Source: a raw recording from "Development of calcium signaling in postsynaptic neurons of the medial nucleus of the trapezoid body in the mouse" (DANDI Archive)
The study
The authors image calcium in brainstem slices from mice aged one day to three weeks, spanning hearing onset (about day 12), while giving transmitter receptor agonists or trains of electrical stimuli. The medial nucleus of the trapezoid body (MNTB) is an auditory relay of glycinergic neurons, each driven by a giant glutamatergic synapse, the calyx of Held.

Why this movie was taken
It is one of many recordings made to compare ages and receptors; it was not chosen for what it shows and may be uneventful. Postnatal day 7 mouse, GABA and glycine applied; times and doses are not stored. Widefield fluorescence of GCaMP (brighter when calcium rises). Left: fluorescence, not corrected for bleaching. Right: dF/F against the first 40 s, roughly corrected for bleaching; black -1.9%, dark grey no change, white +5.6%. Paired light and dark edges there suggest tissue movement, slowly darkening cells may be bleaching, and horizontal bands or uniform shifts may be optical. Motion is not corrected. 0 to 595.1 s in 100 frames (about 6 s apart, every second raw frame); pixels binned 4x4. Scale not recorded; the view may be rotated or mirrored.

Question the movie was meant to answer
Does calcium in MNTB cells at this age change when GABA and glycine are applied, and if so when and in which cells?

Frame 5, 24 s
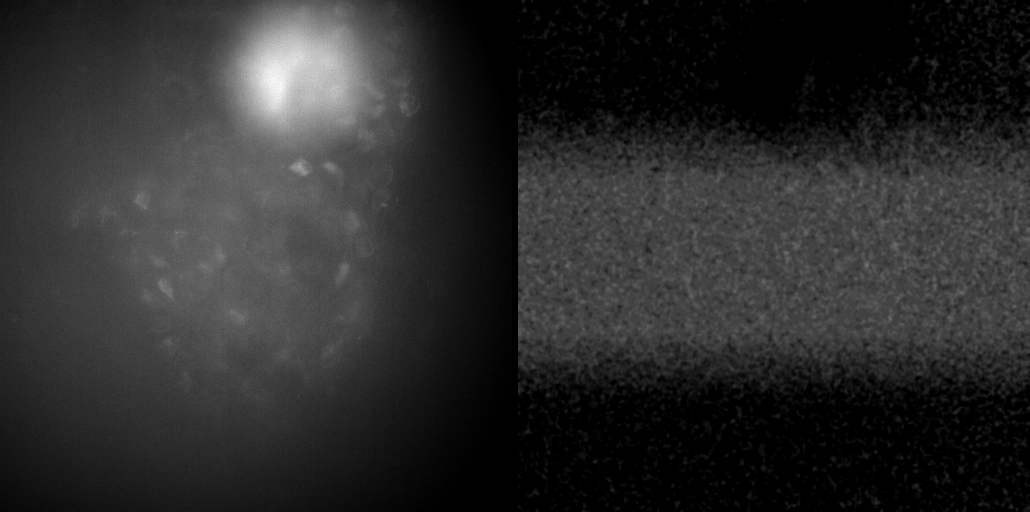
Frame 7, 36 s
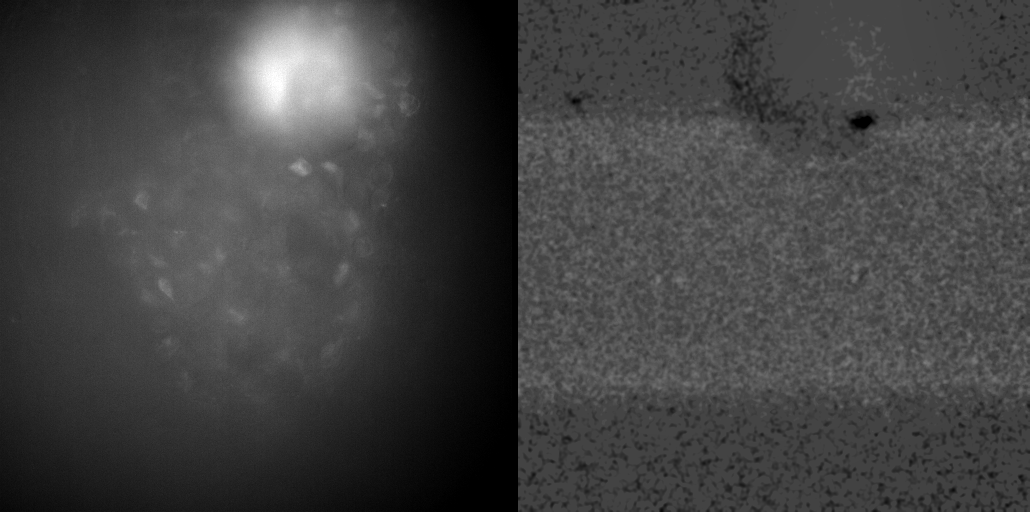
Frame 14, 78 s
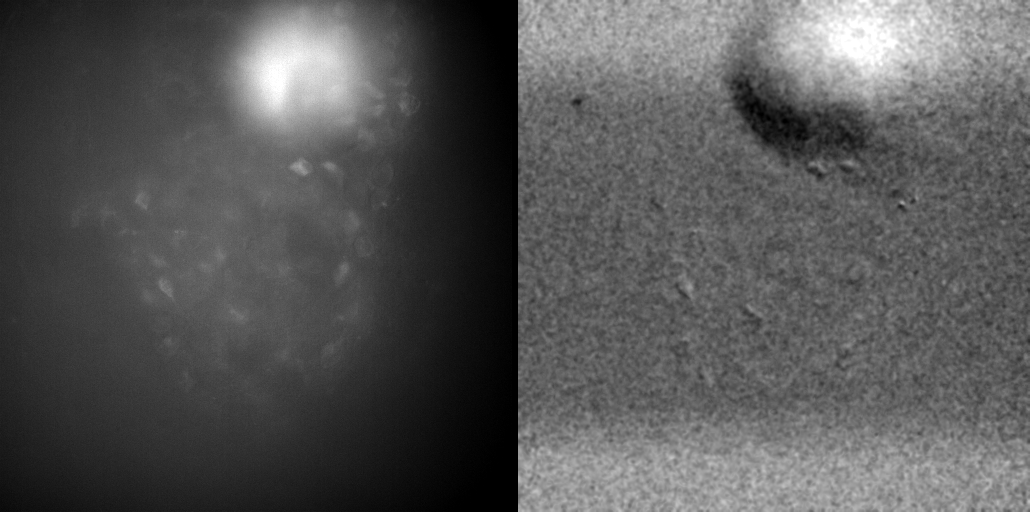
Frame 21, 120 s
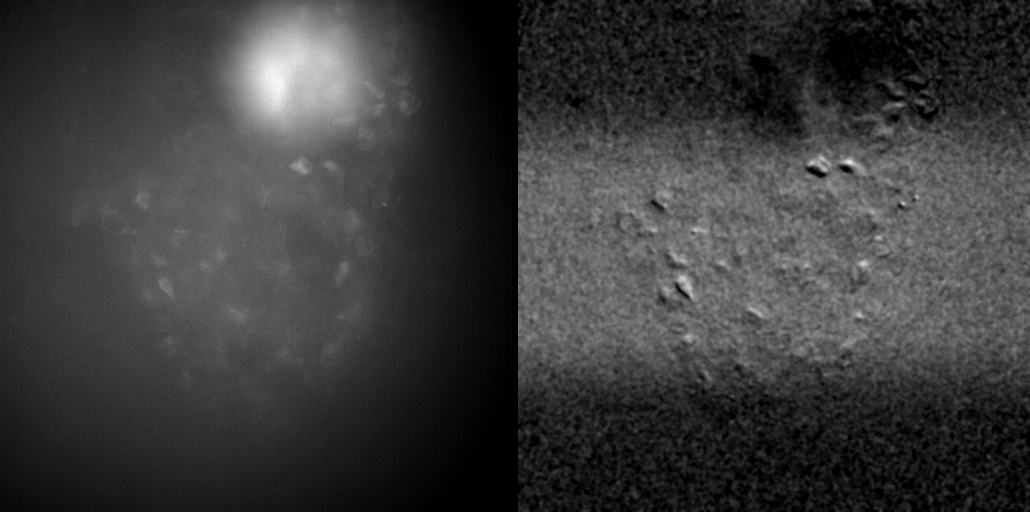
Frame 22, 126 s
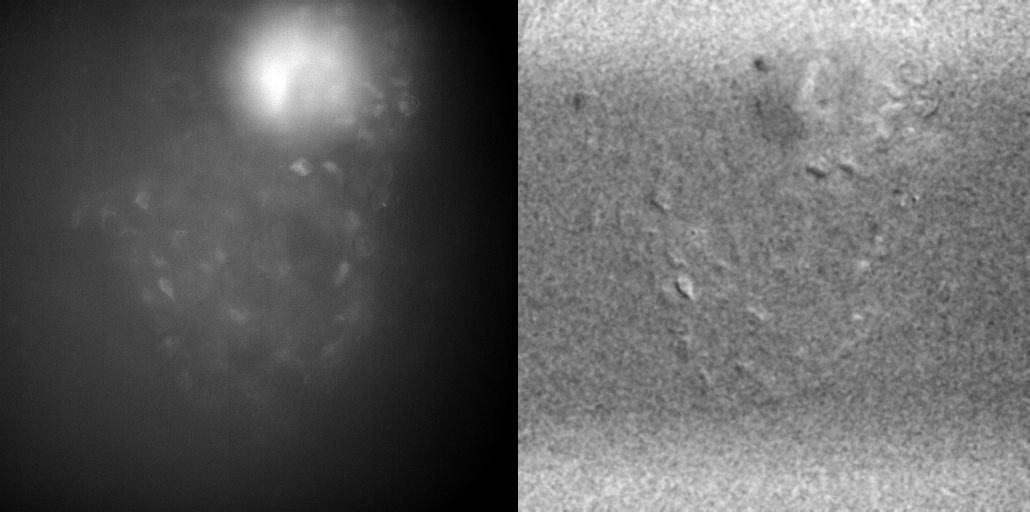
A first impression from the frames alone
A cell that is normally bright and switches off repeatedly. Seen: abrupt losses, over half of its brightness above surroundings in the deep ones, with recovery to a similar level in the same place (30-48, 96, 144-168, 246-270, 301, 367-385 and 445-463 s), while neighbours hold. Inference: high calcium interrupted by pauses, the inverse of the usual transient. A damaged or depolarized cell near the patch, with calcium oscillating between two levels, could do this. The first fall is so early that a drug cause is unlikely.

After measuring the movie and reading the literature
A bright brain cell that repeatedly goes dark
In a brain slice from a week-old mouse, one of 81 bright spots measured repeatedly lost most of its calcium-indicator glow for about half a minute and then returned to about the same brightness, without moving, going out of focus or visibly being covered; the cause is untested.

What is not known comes first. Nobody recorded voltage, blocked a channel or stained for damage in this cell, no same-age second movie was available, and the movie keeps a 100-ms snapshot every 6 s. Everything about cause is inference.

What is seen is solid. In this slice from a seven-day-old mouse, a compact bright body beside a large blurred patch holds about 37 units above its surroundings, then falls to 14, 11, 11, 18 and 24 units around 42, 156, 264, 373 and 451 s, returning each time to about the same level. It is 1 of 81 compact bodies in the movie that does this. The first three falls lose over 60% of local contrast, the last two less; in total light the loss is only about 2-5%.

The obvious artefacts do badly. The lost light has the body's own shape (r 0.97) and stays within about 2 px. Defocus should push light into a halo, yet the halo loses light in 5 of 5 falls. Background changes about 1%, against a covering object. Binning and averaging cannot create a loss confined to one body, and I used the uncorrected left panel. The 6-s sampling is different: a steady faster rhythm could alias into slow dips, and that cannot be tested here.

Some measurements go against a tidy story. The low level is graded, falls take 12-18 s, the roughly 110-s spacing is post hoc (surrogate p 0.03), and the last 130 s show no dip. Sideways tissue displacement correlates weakly with the trace (r 0.20-0.24), whole-field sharpness at 0.27, and a stripe in the patch at 0.38.

I infer real calcium falls from a high resting level (about 70%). Silence interrupting firing or a plateau is my favoured cause; store or pump cycling in a stressed cell is close behind. Two other spots jump reversibly between levels, one up twice and one down once, but with different patterns, and the second lies on the patch edge.

None of five other movies contains such a cell among the candidates inspected, with 9-12 of 12 injected copies recovered in each, but all are from day 1-2 pups. The drug is unlikely: the first fall begins at 24-30 s and the source paper reports no detectable P7 response. The paper passages read do not mention such pauses. Minute-scale alternation of firing and silence is known in Purkinje neurons (PMC3527461), so this is a new case of a known kind, in one cell of unknown identity. A full-rate recording with patch clamp, blockers and a viability dye would decide it.

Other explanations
1. Occlusion by an opaque object: under 3%. The background, over 95% of the light, changes about 1% while body contrast falls 60-70%, and the lost light has the body's shape.

2. Movement or defocus of the body alone: about 6%. For: it lies beside a patch that visibly rearranges; weak dx correlation r 0.20-0.24. Against: fixed centroid, unchanged residual width, halo loses rather than gains light in 5 of 5 dips, neighbours sharp (gain 1.01-1.04 in low frames). A loose cell leaving focus very far and returning exactly is not strictly excluded.

3. Patch glare or optical banding: about 3%. |r| 0.11 or less with patch, top, middle and bottom brightness; patch stripe r 0.38 remains unexplained.

4. Excerpting: about 5%. Frames are 100-ms snapshots (Methods) kept every 6 s. A steady rhythm close to the frame interval or a fraction of it could alias into slow dips, with a beat near 110 s. It cannot be tested without the raw frames or faster data. It would still be real calcium activity, but not half-minute pauses.

5. Injured, calcium-loaded cell with store or pump oscillation: about 30%. For: next to an abnormal bright patch; such neurons are abundant at the surface of neonatal slices (PMC11232372). Against: that paper describes them as not joining network activity; repeated recovery was not seen in the passages read. Also a real calcium fall, so it overlaps with the main 70%.

6. GABA/glycine effect: about 5%. First fall at 24-30 s; source finds no detectable P7 response. Application time is not stored.

7. Non-neuronal cell or process with leaky expression: about 10%, not testable and not exclusive of the others.

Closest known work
Nearest opened: PMC3527461 (passages read). Cerebellar Purkinje neurons in vitro alternate spontaneously between firing and quiescence, with repeat lengths cited as 20 s to 20 min, modelled as sodium-pump driven. Same: one cell, slice, minute-scale interrupted activity. Differs: electrical recording and model, another cell type. Left as new: only an optical example in one cell-sized body at the MNTB of a P7 slice, with firing not measured.

PMC8177503 (opened, passages read): pauses in tonic firing of dopamine neurons inferred from GCaMP6f. Same: less firing read as less calcium. Differs: second-scale, behaviour-evoked.

PMC11232372 (opened, passages read): GCaMP-filled neurons in P8-12 cortical slices. Same: bright, probably stressed cells in young slices. Differs: described as not participating in activity.

PMC11452489 (search entry only): plateau depolarisations dominate calcium signals in culture. Differs: upward transients.

PMC7016939 (search entry only): ultraslow sodium fluctuations of about 8 min in neonatal mouse brain. Differs: ion, region, duration.

PMC13679670 (source, opened): same slices and indicator; agonist responses, not this.

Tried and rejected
Occlusion, motion, defocus, banding and patch brightness were each measured and do not explain the dips. A clean two-level switch is only partly right: the low level is broad. A strict 110-s clock is post hoc and weak (surrogate p 0.03). A partner cell was sought with a whole-field correlation map: no other compact region passed |r| 0.5 except an 18-px piece of background ring that is a by-product of local background subtraction. Dip and step searches in other movies gave many hits in drifting or moving tissue, often at shared times, so raw hit counts were not used as evidence. The half-max area of 515 px merges with patch glare and was replaced by the loss map. The right panel was not used for amplitudes: its first-40-s baseline includes the first dip and it clips.

